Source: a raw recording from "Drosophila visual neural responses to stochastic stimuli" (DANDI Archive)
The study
The authors image neurons of the motion-detection circuit in the optic lobe of living fruit flies viewing visual stimuli. They alter ion channel expression in single cell types to ask how the timing of excitatory and inhibitory inputs affects the speed tuning of the direction-selective T4 and T5 cells.

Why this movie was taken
It is one of many recordings collected to measure response dynamics of individual cell types, with and without manipulation. This is a female control fly (CT1_GC6f, no manipulation listed); other flies carry RNAi against the calcium channel cacophony in CT1. The inhibitory amacrine cell CT1 expresses GCaMP6f (brighter when calcium rises; excitation 930 nm). The label does not say which part of the optic lobe is in view. One grey panel, enlarged 2x, fixed contrast, 1 px smoothing. The clip is a 60 s excerpt (raw frames 5431-6210 of 11577), 4 raw frames averaged per movie frame, about 0.31 s apart if the stated 13 Hz is right (the series header says 3 Hz). Frames seem already motion-corrected; bleaching is uncorrected. Stimulus content and times are not stored; stripes or uniform flicker are probably stray stimulus light. Scale not recorded; the view may be rotated or mirrored.

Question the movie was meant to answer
Does CT1 calcium fluorescence change over time while visual stimuli are used, and if so where, when and how quickly?

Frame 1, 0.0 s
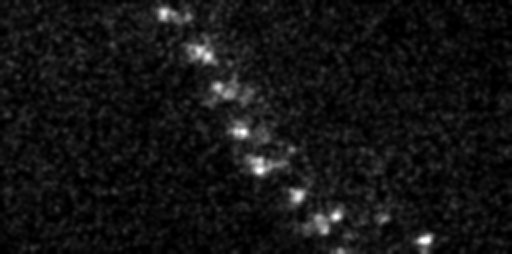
The bright clusters are most likely terminals of CT1, a single GABAergic amacrine cell that tiles the optic lobe's columns. From other work, each CT1 puts one terminal in nearly every column of medulla layer M10 and again in lobula layer Lo1. Thin neurites join the terminals, isolating them electrically so that each acts as a local unit. Medulla terminals respond mainly to brightening and inhibit T4 dendrites; lobula terminals respond mainly to darkening and inhibit T5. This inhibition arrives offset in space and time from excitation, helping T4 and T5 reject motion in the wrong direction. Calcium entering through voltage-gated channels such as cacophony probably shapes terminal signals and GABA release, so this unmanipulated fly shows the normal timing.

Here the terminals form a diagonal row of roughly regularly spaced clusters, as expected for one thin layer cut across neighbouring columns, with little signal between them. One terminal sends out a short, dim process, perhaps a fine branch. Terminals differ in brightness, but in one frame this could reflect calcium, GCaMP6f amount or how the focal plane cuts them. They hold enough signal to be seen, yet whether they are resting or responding needs later frames, as does telling M10 from Lo1.

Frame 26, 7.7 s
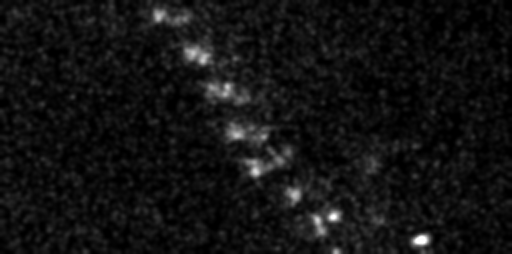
CT1's terminals dim together at about 4.6 to 5.2 s, the clearest shared change in these 7.7 s. The row's summed signal falls by about a fifth from its level near 4 s, and most main bodies and side lobes take part, though unevenly. It rebounds partly by 5.5 s and then stays slightly low, so several terminals, including the one at the upper end, finish dimmer than at the start. The isolated bright cluster at the far lower end holds its signal. A brief drop in calcium shared by neighbouring columns would do this, as CT1's visual inputs could fall silent together. A slight sideways shift of the tissue at the same time leaves movement possible. The rebound argues against bleaching. No wave travels along the row.

No single terminal brightens and then decays clearly above the flicker. GCaMP6f signals can fade within about a second, so weak or very brief local responses could be lost in the noise.

The dim process persists, so it is probably a real CT1 branch. It looks forked at 7.7 s, but one frame cannot establish a second arm. Neighbouring terminals carry fainter extensions on the same side, suggesting an arrangement repeated column by column. M10 and Lo1 still cannot be told apart.

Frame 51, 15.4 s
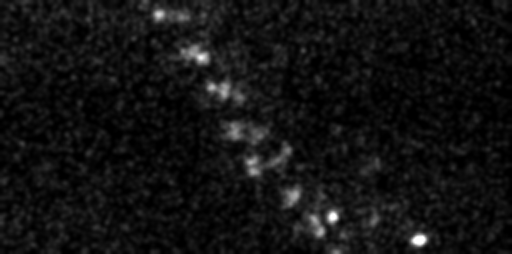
CT1's terminals lose signal together just before 15 s, and this looks like a shared fall in calcium. From about 9.8 s the row brightens by roughly a fifth above its earlier level, then stays about a tenth above average until 14.5 s. Between 14.5 and 15.1 s its summed signal drops by nearly a third, in the main bodies, the side lobes and the branch alike, and it is still low at 15.4 s. The isolated far bright spot does not fall with them, as it would if the tissue had sunk out of focus or the laser had dimmed. A small shift accompanies the start of the drop, but sharing across every terminal favours calcium.

The weaker dip near 5 s came about ten seconds earlier. CT1's terminals are reported to act as independent units (PMC7069908), so a fall this simultaneous probably comes from visual input common to many columns rather than from a signal spreading along CT1; no wave travels along the row. The earlier recovery and this abrupt loss also rule out bleaching as the main cause.

The dim branch persists, but the fork seen at 7.7 s does not, so it was probably noise. Fainter extensions beside several terminals also persist, supporting a repeated columnar arrangement.

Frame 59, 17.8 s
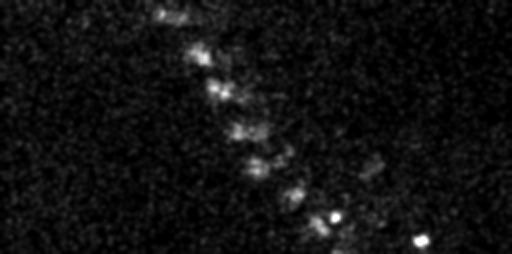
CT1's terminals recover together from the low near 15 s, so calcium has probably risen again across all the visible columns. The summed signal is still low at 15.7 s and climbs by more than a third to 16.3 s, in main bodies, side lobes and branch. The compact spot near the lower terminals and the isolated far spot do not join the rise. That selectivity argues against focus or laser power, and fits renewed visual drive to many columns at once. The branch breaks up at 16.3 s and looks continuous again at 16.6 s, too quickly for real remodelling, so small focus changes run beneath the calcium signal.

Movement then dominates. At 17.2 s the row shifts and the far spot dims; at 17.5 s the compact spot almost vanishes while several terminals blur, and both spots are back by 17.8 s. Such a dip and recovery within about 0.6 s is faster than calcium usually allows and comes with displacement, so the tissue probably passed briefly through the focal plane. The compact spot may therefore be a small structure, perhaps a neurite seen end-on. The far spot, earlier called a terminal, could be one too.

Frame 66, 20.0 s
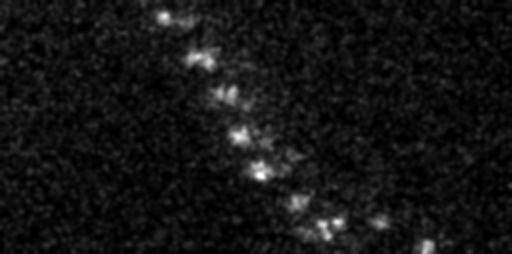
CT1's terminals brighten together at 18.5-18.8 s, then tissue movement takes over. The summed signal is about a fifth above its level on either side, and main bodies, side lobes and the branch all share in it while the row barely shifts. The compact spots do not rise clearly with them. A short calcium rise shared by the columns would look like this, although it lasts only two frames and a small depth change could add to it.

By 20.0 s the whole row has shifted slightly in one direction, its spacing nearly unchanged. The branch-bearing terminal and its neighbour up the row look brighter than at 17.8 s, while the far compact spot dims near the edge of the view. Mixed changes during a shared displacement suggest a new focal plane, though a small local calcium rise in those two terminals cannot be excluded.

Likewise, a faint patch beside the row fades after 18.2 s, while another nearer the far spot comes and goes and is clearest at 20.0 s. These are probably CT1 processes at different depths.

At 19.1 s a thin line runs from the neighbour toward the branch, then disappears by 19.4 s. It may be a neurite briefly in focus; one frame cannot rule out noise, and growth would be far slower.

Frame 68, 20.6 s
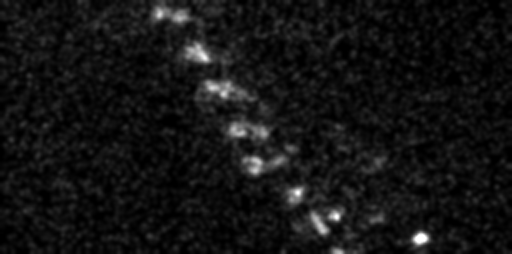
CT1's terminals mostly come back into focus here, with the row as a whole fairly bright. The row and the far compact spot shift together, reversing the earlier displacement. The terminals look diffuse at 20.3 s, then by 20.6 s show finer structure. The far spot brightens sharply, and signal moves between parts of each terminal rather than rising everywhere, so most of the change is a new focal plane, though shared calcium could add to it.

The sharper view shows that the branch-bearing terminal is curled around a darker centre, with its branch again distinct. CT1 may be wrapping another neuron's process there, or an organelle may be excluding GCaMP6f. The side lobes of several terminals, including its upper neighbour and the uppermost one, strengthen on the same side while their main bodies do not, supporting a repeated columnar arrangement. Below, a rod-like profile suggests a neurite lying in the plane, and more signal lies at the lower edge of the view, at about the row's next position.

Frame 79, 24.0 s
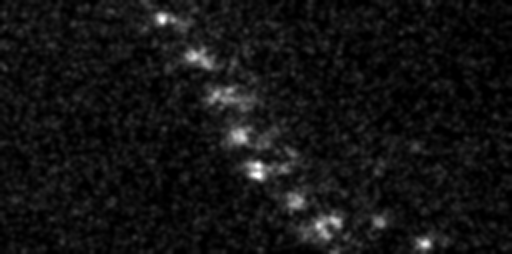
CT1's terminals hold a fairly high shared signal to 21.2 s, then drift slowly lower, while the tissue moves back and forth between focal depths. When the far compact spot is bright (20.6-21.5 and 22.8-23.4 s), the side lobes of the branch-bearing terminal's upper neighbour are distinct. When it dims (21.8-22.2 and 23.7-24.0 s), those lobes weaken, while the branch-bearing terminal's main body becomes compact and bright. A shared calcium change should not keep exchanging brightness between parts of a terminal, whereas brain movement can. The summed row signal changes little with these exchanges; its gentle decline of about a tenth could be calcium falling slowly in all columns.

The dark centre in the branch-bearing terminal gives way to two stacked spots by 24.0 s, so it may be an internal gap cut at different depths. Its branch looks like a chain of spots along one curved course, consistent with a bent or beaded process crossing the plane. In the lowest cluster, the compact spot dims and brightens with the far spot while the rod beside it does not, so it may be a separate CT1 neurite rather than part of that terminal.

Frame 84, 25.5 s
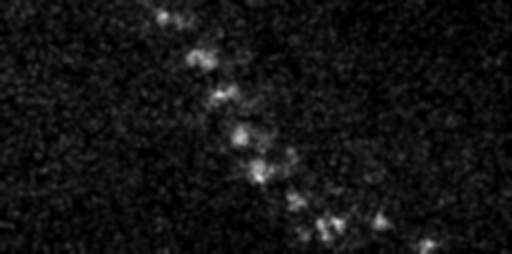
CT1's terminals dim together before 25 s, the third such shared fall, each about ten seconds after the last. Between 24.6 and 25.2 s the row's summed signal drops by about a quarter, in main bodies, side lobes and branch, while the tissue hardly shifts and the far and compact spots hold close to their usual level. Focus would trade brightness between these structures rather than take it from every terminal, so calcium has probably fallen in all the visible columns at once. Regular timing points to a repeating visual stimulus, though none is recorded. A fall need not mean lost excitation only: lobula CT1 terminals are reported to lower their calcium when their receptive-field centre brightens (PMC8371135).

Brain movement brackets the fall. Just after 24.0 s the far spot becomes very bright, the upper neighbour's side lobe strengthens and the branch-bearing terminal's main body dims. By 25.5 s the row has shifted, the far spot has dimmed near the edge of the view, and the patch between it and the row has returned, as at 20.0 s. The branch-bearing terminal and its upper neighbour look brighter again at that depth even though the row as a whole remains low.

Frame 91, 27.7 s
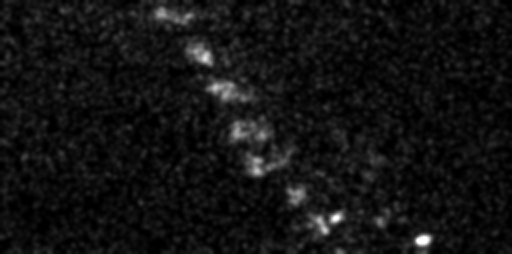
CT1's terminals regain part of their signal after the shared low near 25 s, while brain movement carries the same structures in and out of focus. The row's summed signal climbs unevenly from about four-fifths of its average at 25.5 s to near average by 26.8 s, then slips slightly by 27.4 s. The far compact spot is bright from 25.8 to 26.8 s, dims at 27.1 s as it sits closer to the edge of the view, and is bright again by 27.7 s. The row shifts with it, and the off-row patch fades and partly returns in opposition. These exchanges are focus; the slower recovery across the row is more likely calcium.

The branch-bearing terminal alternates between one compact body and two stacked spots, with its branch continuous at 26.2 and 27.7 s. Those stacked spots now accompany a bright far spot, whereas at 24.0 s it was dim, so the tissue probably moves through several depths and sideways, not between just two.

The compact spot in the lowest cluster brightens sharply at 26.2 s without its neighbouring rod matching it, again suggesting a separate CT1 neurite crossing the plane, although a local calcium rise there cannot be excluded.

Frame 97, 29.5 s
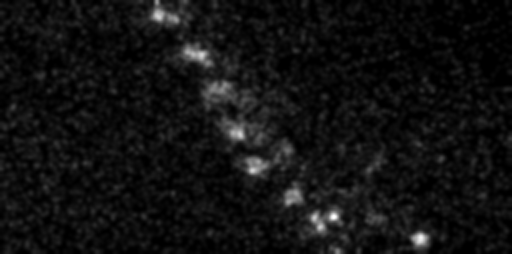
CT1's terminals hold a nearly steady signal while the tissue is fairly still, from 27.7 to 28.9 s. With less movement to confuse the reading, the summed row stays slightly below its average, with small unsynchronised differences between terminals, so calcium has probably levelled off after its partial recovery from the 25 s low. Brief or weak local responses could still be lost in the noise.

Movement then returns. At 29.2 s the row shifts toward the far spot's edge of the view; that spot dims abruptly, the deeper or shallower patch sharpens, and most of the branch vanishes except near its tip. By 29.5 s the row has shifted back, the spot and branch have partly recovered and the patch has faded. The branch-bearing terminal's main body stays bright throughout, so a shared calcium fall is unlikely.

The lowest cluster's rod and compact spot blur together at 29.2 s and separate again, while only the compact spot loses much signal, so they need not belong to one terminal. A thin line above the uppermost terminal at 29.5 s may be a connecting neurite, but one frame cannot establish it.

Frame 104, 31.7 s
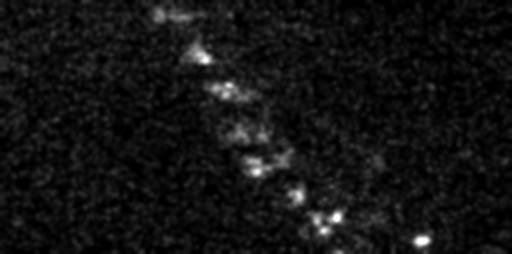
CT1's terminals brighten together from 29.5 to 30.8 s, a shared rise of about a fifth that probably reports calcium climbing in all the visible columns. Main bodies, side lobes and branch all gain, including the second and third terminals, the one below the branch-bearing one and the rod in the lowest cluster. The compact spots do not follow the same course. The previous crests of the row's signal came near 10 and 21 s, so the rhythm of about ten seconds seems to continue, as expected if a repeating stimulus drives many columns.

Brain movement then adds another focal cycle. By 31.1 s the row has shifted, the far spot has nearly vanished at the edge of the view, and the off-row patch has sharpened. By 31.4 s the far spot is bright again and the patch has faded, with the stacked spots and continuous branch clear at 31.7 s. The branch-bearing terminal's upper neighbour peaks in its main body at 31.1 s and has faded by 31.4 s; that peak coincides with the shift, and so fast a fall favours focus.

The uppermost terminal's side lobe looks drawn out by 31.7 s as its body dims, probably a thin process entering focus. The line above it at 29.5 s is gone by 29.8 s, so it remains unconfirmed as a neurite.

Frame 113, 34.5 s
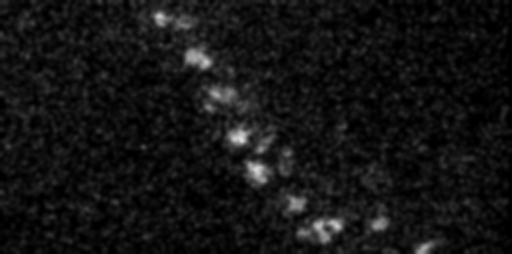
CT1's terminals keep a fairly level shared signal through two more focal excursions, apart from a brief rise near 32.3 s. By 32.6 s the row has shifted, the far spot has dimmed and the off-row patch has sharpened; by 33.2 s this has reversed and holds until 33.8 s, then the shift returns, larger, by 34.5 s. The branch-bearing terminal's upper neighbour brightens in its main body with both shifts, as it did at 31.1 s, so focus explains it better than a local response. Summed over the row these exchanges nearly cancel, which suggests that calcium stays near the middle of its range and is perhaps just starting to fall by 34.5 s.

At the 34.5 s depth, the lowest cluster's rod and compact spot seem to meet around a dark centre. They could be one curled terminal, but the spot has been dimming with the far spot rather than with the rod, which favours a separate neurite. The far spot now extends as a curved streak at the edge of the view, so it is probably a neurite that was being cut across. The branch and the neighbour's side lobe both look detached from their terminals, probably because their connections lie out of plane.

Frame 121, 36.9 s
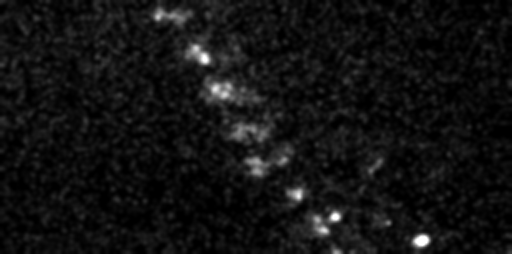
CT1's terminals fall together again at about 35.4 s, ten seconds after the last shared low. The row's summed signal drops by about a quarter from 34.2 s, with main bodies, side lobes and branch all dim, while the compact spot in the lowest cluster and the far spot are both bright and the tissue has hardly shifted. That combination fits calcium falling in many columns at once, not a loss of focus. A fourth repeat at the same spacing strengthens the case for a regular stimulus, though timing alone cannot say whether it was a light change or a moving pattern.

Movement acts on top of this. By 34.8 s the row has shifted back from the 34.5 s depth and the far spot is compact again. It dims at 36.3-36.6 s as the off-row patch sharpens, then recovers strongly by 36.9 s. The branch-bearing terminal's upper neighbour brightens in its main body with the shift and fades after it, as expected from focus.

The second and third terminals are brighter at 36.9 s, which may be the start of recovery or simply sharper focus. The branch and the neighbour's side lobe both rejoin their terminals by 36.9 s, supporting connections that had been out of plane. Beyond the row, a faint oblique streak is clearest at 36.9 s, probably another thin CT1 process.

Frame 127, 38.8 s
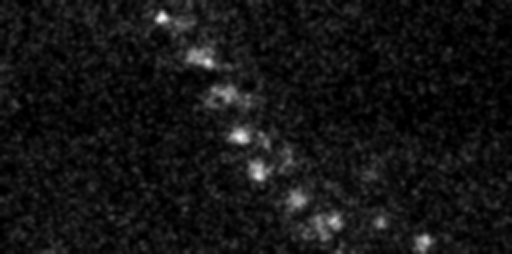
CT1's terminals recover slowly from the 35 s low, the row's summed signal rising to about average by 38.2-38.5 s. The climb is slow enough for GCaMP6f and includes the main bodies of the lower terminals and the branch, so calcium is probably returning across the columns, as it did after earlier lows.

Over the same period the tissue moves, more slowly than before, into the familiar second depth. The far spot remains bright to about 37.8 s, then fades stepwise to 38.8 s as the off-row patch becomes a compact spot and the lowest cluster's rod and compact spot blur together. The branch-bearing terminal's upper neighbour concentrates into a bright main body while its side lobe weakens and separates. Calcium would not readily redistribute signal within one terminal this way, so most of that change is focus, with part of the shared recovery beneath it.

The brighter second and third terminals at 36.9 s had already dimmed by 37.2-37.5 s, so that brightening was mainly a sharper view. The third shows a dark centre at 38.8 s, probably another gap or wrapped process. The oblique streak has blurred into a faint patch.

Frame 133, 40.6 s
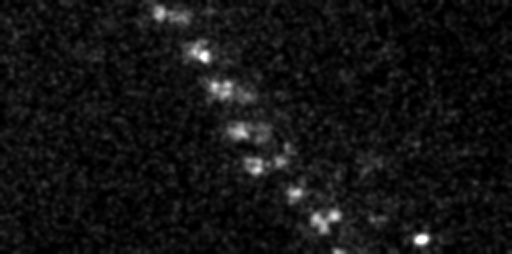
CT1's terminals hold a signal near or slightly above average while the tissue makes another focal cycle: a quick return from the second depth, a drift back, then another quick return. By 39.1 s the far spot is bright and the row has shifted. The spot fades from 39.7 to 40.3 s as the off-row patch reappears and the branch dims, then both spot and branch recover by 40.6 s. Muscle or gut activity probably pulls on the brain this way. Summed over the row, the signal is highest at 39.7 and 40.6 s, modest compared with earlier crests, so calcium is probably fairly high but without a sharp response.

The branch-bearing terminal's upper neighbour loses its bright main body by 39.1 s as its side lobe strengthens, then becomes compact again by 40.3 s. That rapid, repeatable exchange marks it as focus. Its body stays fairly bright at 40.6 s, as does one spot in the second terminal, so weak local signals remain possible.

The lowest cluster's parts now look joined in a V while the far spot is bright. The compact spot still brightens and dims with the far spot, so the V may be two CT1 structures lying close together. The branch-bearing terminal again surrounds a darker centre.

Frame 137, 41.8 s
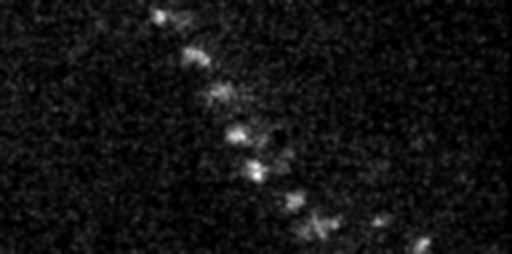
CT1's terminals stay close to their average until about 41.5 s, then pass toward the second focal depth, so no calcium transient separates from brain movement here. The far spot stays bright through 41.5 s; by 41.8 s it is dimmer and nearer the edge of the view, the row has shifted with it, and the off-row patch has sharpened.

The branch-bearing terminal's main body brightens from 41.2 to 41.8 s, starting slightly before the large shift. A local calcium rise is possible, but its branch dims at 41.8 s and the third terminal down the row also weakens, which fits focus better. The second terminal's bright spot at 40.6 s had faded by 40.9 s, giving little support for a sustained local signal.

The branch is a continuous curved process at 41.2-41.5 s, strengthening its identity as a CT1 neurite. The far spot draws out obliquely from 41.2 s, again suggesting a neurite. The lowest cluster's V persists to 41.2 s, then spreads into finer crossing profiles at 41.8 s, when the compact spot has lost about half its signal and the rod much less. That is more like two neighbouring CT1 structures leaving the plane at different depths than one terminal.

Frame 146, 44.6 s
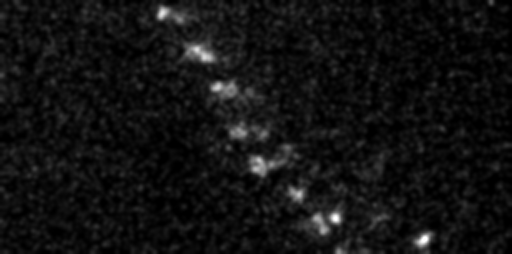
CT1's terminals rise together and then fall together after the tissue returns to focus, and with little movement to blur it this looks like calcium. The far spot regains full brightness by 42.5 s as the row shifts and the off-row patch fades, and the tissue then stays near one plane. The row's summed signal climbs to a tenth above average by 43.1 s, then drops by about a quarter by 44.0 s in nearly every main body, side lobe and the branch. It stays low to 44.6 s, while the far spot stays near its average. A shared loss of visual drive, or a stimulus that lowers CT1's calcium, could cause this.

The terminal just below the branch-bearing one shows it well: brighter at 42.5-43.1 s and weaker by 43.7-44.3 s, at a pace that suits GCaMP6f. Its outline also changes a little, so small focus drift may add to it. The upper neighbour's signal spreads from a compact body into its side lobe by 42.8 s, which is more like focus.

The branch is traceable from its terminal in most frames, confirming a stable CT1 process. Signal recurring at the lower edge lies at the row's next position, so it is probably the next column's terminal.

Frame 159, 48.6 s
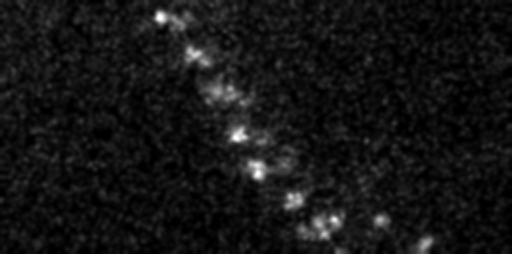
CT1's terminals reach their deepest shared low at 45.2-45.5 s, and calcium is the best explanation. The row's summed signal is about 40% below its level at 43.1 s, and every main body, the side lobes and the branch dim together while the row moves little. The far and compact spots lose only about a tenth, so focus or a change in laser power would not account for it. The low comes ten seconds after the one at 35.4 s, the fifth in a regular series. All columns then recover over about three seconds, with the row above average by 48.0 s. Since CT1's terminals respond as separate units in other work (PMC7069908), such agreement suggests common visual input to many columns. The descent is stepped and the recovery slow, so the trace may mix stimulus-driven changes in CT1's inputs with GCaMP6f's own delay.

By 48.6 s focus clearly shifts: the off-row patch becomes a compact spot, the far spot dims and the branch fades, with only a small sideways displacement. The tissue has therefore probably moved mainly in depth. The branch-bearing terminal keeps two bright stacked spots and the uppermost terminal brightens at one end, so this is not an exact return to the earlier second depth. The lowest cluster gains extra profiles, probably more of its terminal entering the plane.

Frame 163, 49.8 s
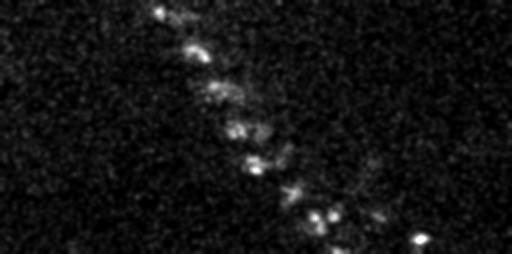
CT1's terminals keep the high shared signal they regained after the 45 s low, while the tissue returns quickly from the 48.6 s depth. The row's summed signal stays about a tenth above average from 48.0 to 49.5 s, and is still above it at 49.8 s, even as the focal plane changes. This supports a real, sustained calcium recovery across the columns, because the focus change merely moves brightness between structures. By 48.9-49.2 s the far spot becomes compact and very bright, the off-row patch fades and the lowest cluster loses its extra profiles, and the branch-bearing terminal's upper neighbour dims in its main body.

The terminal just below the branch-bearing one brightens at 49.2 s and is weaker by 49.5 s. The branch-bearing terminal gains a bright lower spot by 49.8 s. These could be local calcium signals, but both change shape and their timing differs, so focus drift is at least as likely.

The branch-bearing terminal forms a ring around a dark centre at 48.9 s, again consistent with wrapping another process or with an organelle excluding GCaMP6f. Its branch is nearly continuous at 49.5 s. The patch faintly returns while the far spot stays bright, suggesting an intermediate depth.

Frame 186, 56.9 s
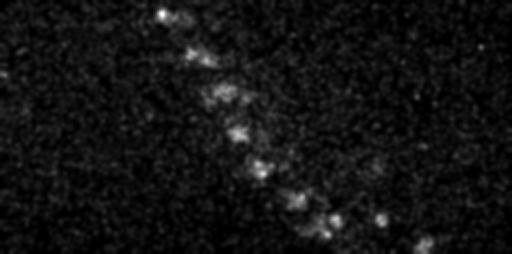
CT1's terminals crest together at 50.2-50.5 s, decline gradually and then drop together at 56.0 s, so calcium appears to complete another cycle. The summed row signal starts about a fifth above average, is near average by 54 s, and falls to about four-fifths of average at 56.0-56.6 s. Main bodies, side lobes and branch all dim at 56.0 s, including the uppermost terminal, while the far spot and lowest cluster's compact spot hold and the tissue is nearly still. Focus therefore does not explain this drop. It comes just over ten seconds after the 45 s low, close to the earlier spacing. A slow sag followed by a sharper fall could be CT1's response decaying under steady stimulation before the stimulus changes; band-pass decay is reported for CT1 (PMC7069908).

Movement is superimposed. The far spot weakens at 54.2-54.5 s, recovers, and is dim and split at the edge of the view at 56.9 s as the off-row patch becomes a compact spot. At that depth the uppermost terminal looks bright again, although the row as a whole is still low. The branch goes from continuous at 51.1 s to beaded, then nearly lost; the beads may be small swellings along it.

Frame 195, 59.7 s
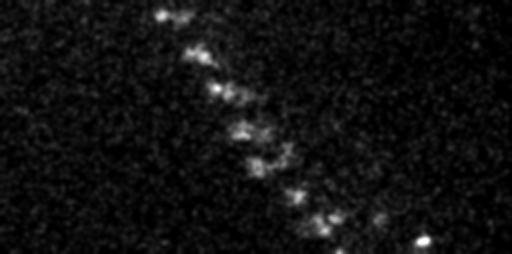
CT1's terminals recover most of their shared signal after the 56 s low: the summed row returns to about average by 57.5 s, sags slightly to 59.1 s and is just above average at 59.7 s. The first part overlaps with a return from the second focal depth, but the low began before that excursion and affected all the columns, so calcium recovery remains the better reading for the row as a whole. Movement continues on top: the far spot dims at 58.8 s as the off-row patch briefly strengthens, and it is very bright again at 59.1 s.

The branch-bearing terminal's upper neighbour dims at 59.1 s and partly recovers by 59.7 s, and the third terminal gains a bright spot at 59.7 s. Either could be local calcium, but each is seen briefly amid movement.

The branch is continuous at 57.2 and 59.7 s but mostly one spot at 59.1 s, so its beads come and go with the plane; a curved process and real swellings could both contribute.

Across the minute, CT1 shows a row-wide fluctuation repeating about every ten seconds, with lows near 5, 15, 25, 35, 45 and 56 s. It probably reflects calcium driven by a repeating stimulus. M10 and Lo1 remain unresolved.

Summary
CT1 is one GABAergic amacrine cell with a terminal in nearly every column of medulla layer M10 and lobula layer Lo1 (PMC6338461). The terminals respond as independent units, to brightening in the medulla and darkening in the lobula (PMC7069908), and inhibit T4 or T5 dendrites. Calcium entry, probably partly through cacophony, should shape that inhibition.

In this unmanipulated cell, a row of terminals, about one per column, dims and brightens together about every ten seconds. Lows fall near 4.9, 15.1, 25.5, 35.4, 45.5 and 56.3 s, and no wave crosses the row. On average the row loses about a quarter of its signal, most of it within a second, regains part within the next second and climbs back over about four. The 45 s low is deepest, about 40% below the level two seconds earlier. Separate, quicker focal shifts, probably from muscle or gut movement, are frequent at about 17-26, 29-41, 48-49 and 56-59 s. They dim the far compact spot and sharpen an off-row patch, but barely change the row's summed signal.

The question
Yes, CT1 fluorescence changes over time, and most of the shared change is probably calcium. The ten-second rhythm accounts for about 40% of the row's variation. It is in step in all the terminals, their side lobes and the branch, and remains after allowing for focus. The far spot, off-row patch and background do not carry it, and the lowest cluster's compact spot hardly does, so movement, laser power and stray light are poor explanations. Another control fly in the dataset shows about the same period. A repeating stimulus is therefore likely, but without its times I cannot say whether the falls follow brightening, darkening or motion. Changes within one terminal over 0.3-1 s mostly exchange brightness between its parts, which favours focus; weak local responses cannot be excluded. Only slight net dimming over the minute argues against strong bleaching.

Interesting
1. Every visible column falls together, and the fall is sharper than the recovery. Lobula CT1 terminals lower their calcium when their receptive-field centre brightens (PMC8371135), so a bright phase could cause the lows there; in the medulla a dark phase might. I am fairly confident of the shared rhythm, much less of its sign. Stimulus times, with and without cacophony RNAi, would show what drives it and whether the channel sets its speed.

2. The compact spot within the lowest cluster and the far spot largely ignore the rhythm and change with focus together, while the branch and side lobes follow the terminals. The spots may be CT1 neurites outside the local compartments, or structures with little calcium change; branch and lobes probably belong to their terminals. Confidence is moderate. Sparse labelling or connectome reconstruction would tell.

3. The branch-bearing terminal repeatedly shows two stacked bodies or a ring around a darker centre (20.6 and 48.9 s). CT1 may wrap a T4 or T5 dendrite or another columnar process, or an organelle may exclude GCaMP6f. Confidence is moderate that the gap is real, low for its cause. Two-colour z-stacks with T4/T5 labelled, or electron microscopy, could test it.

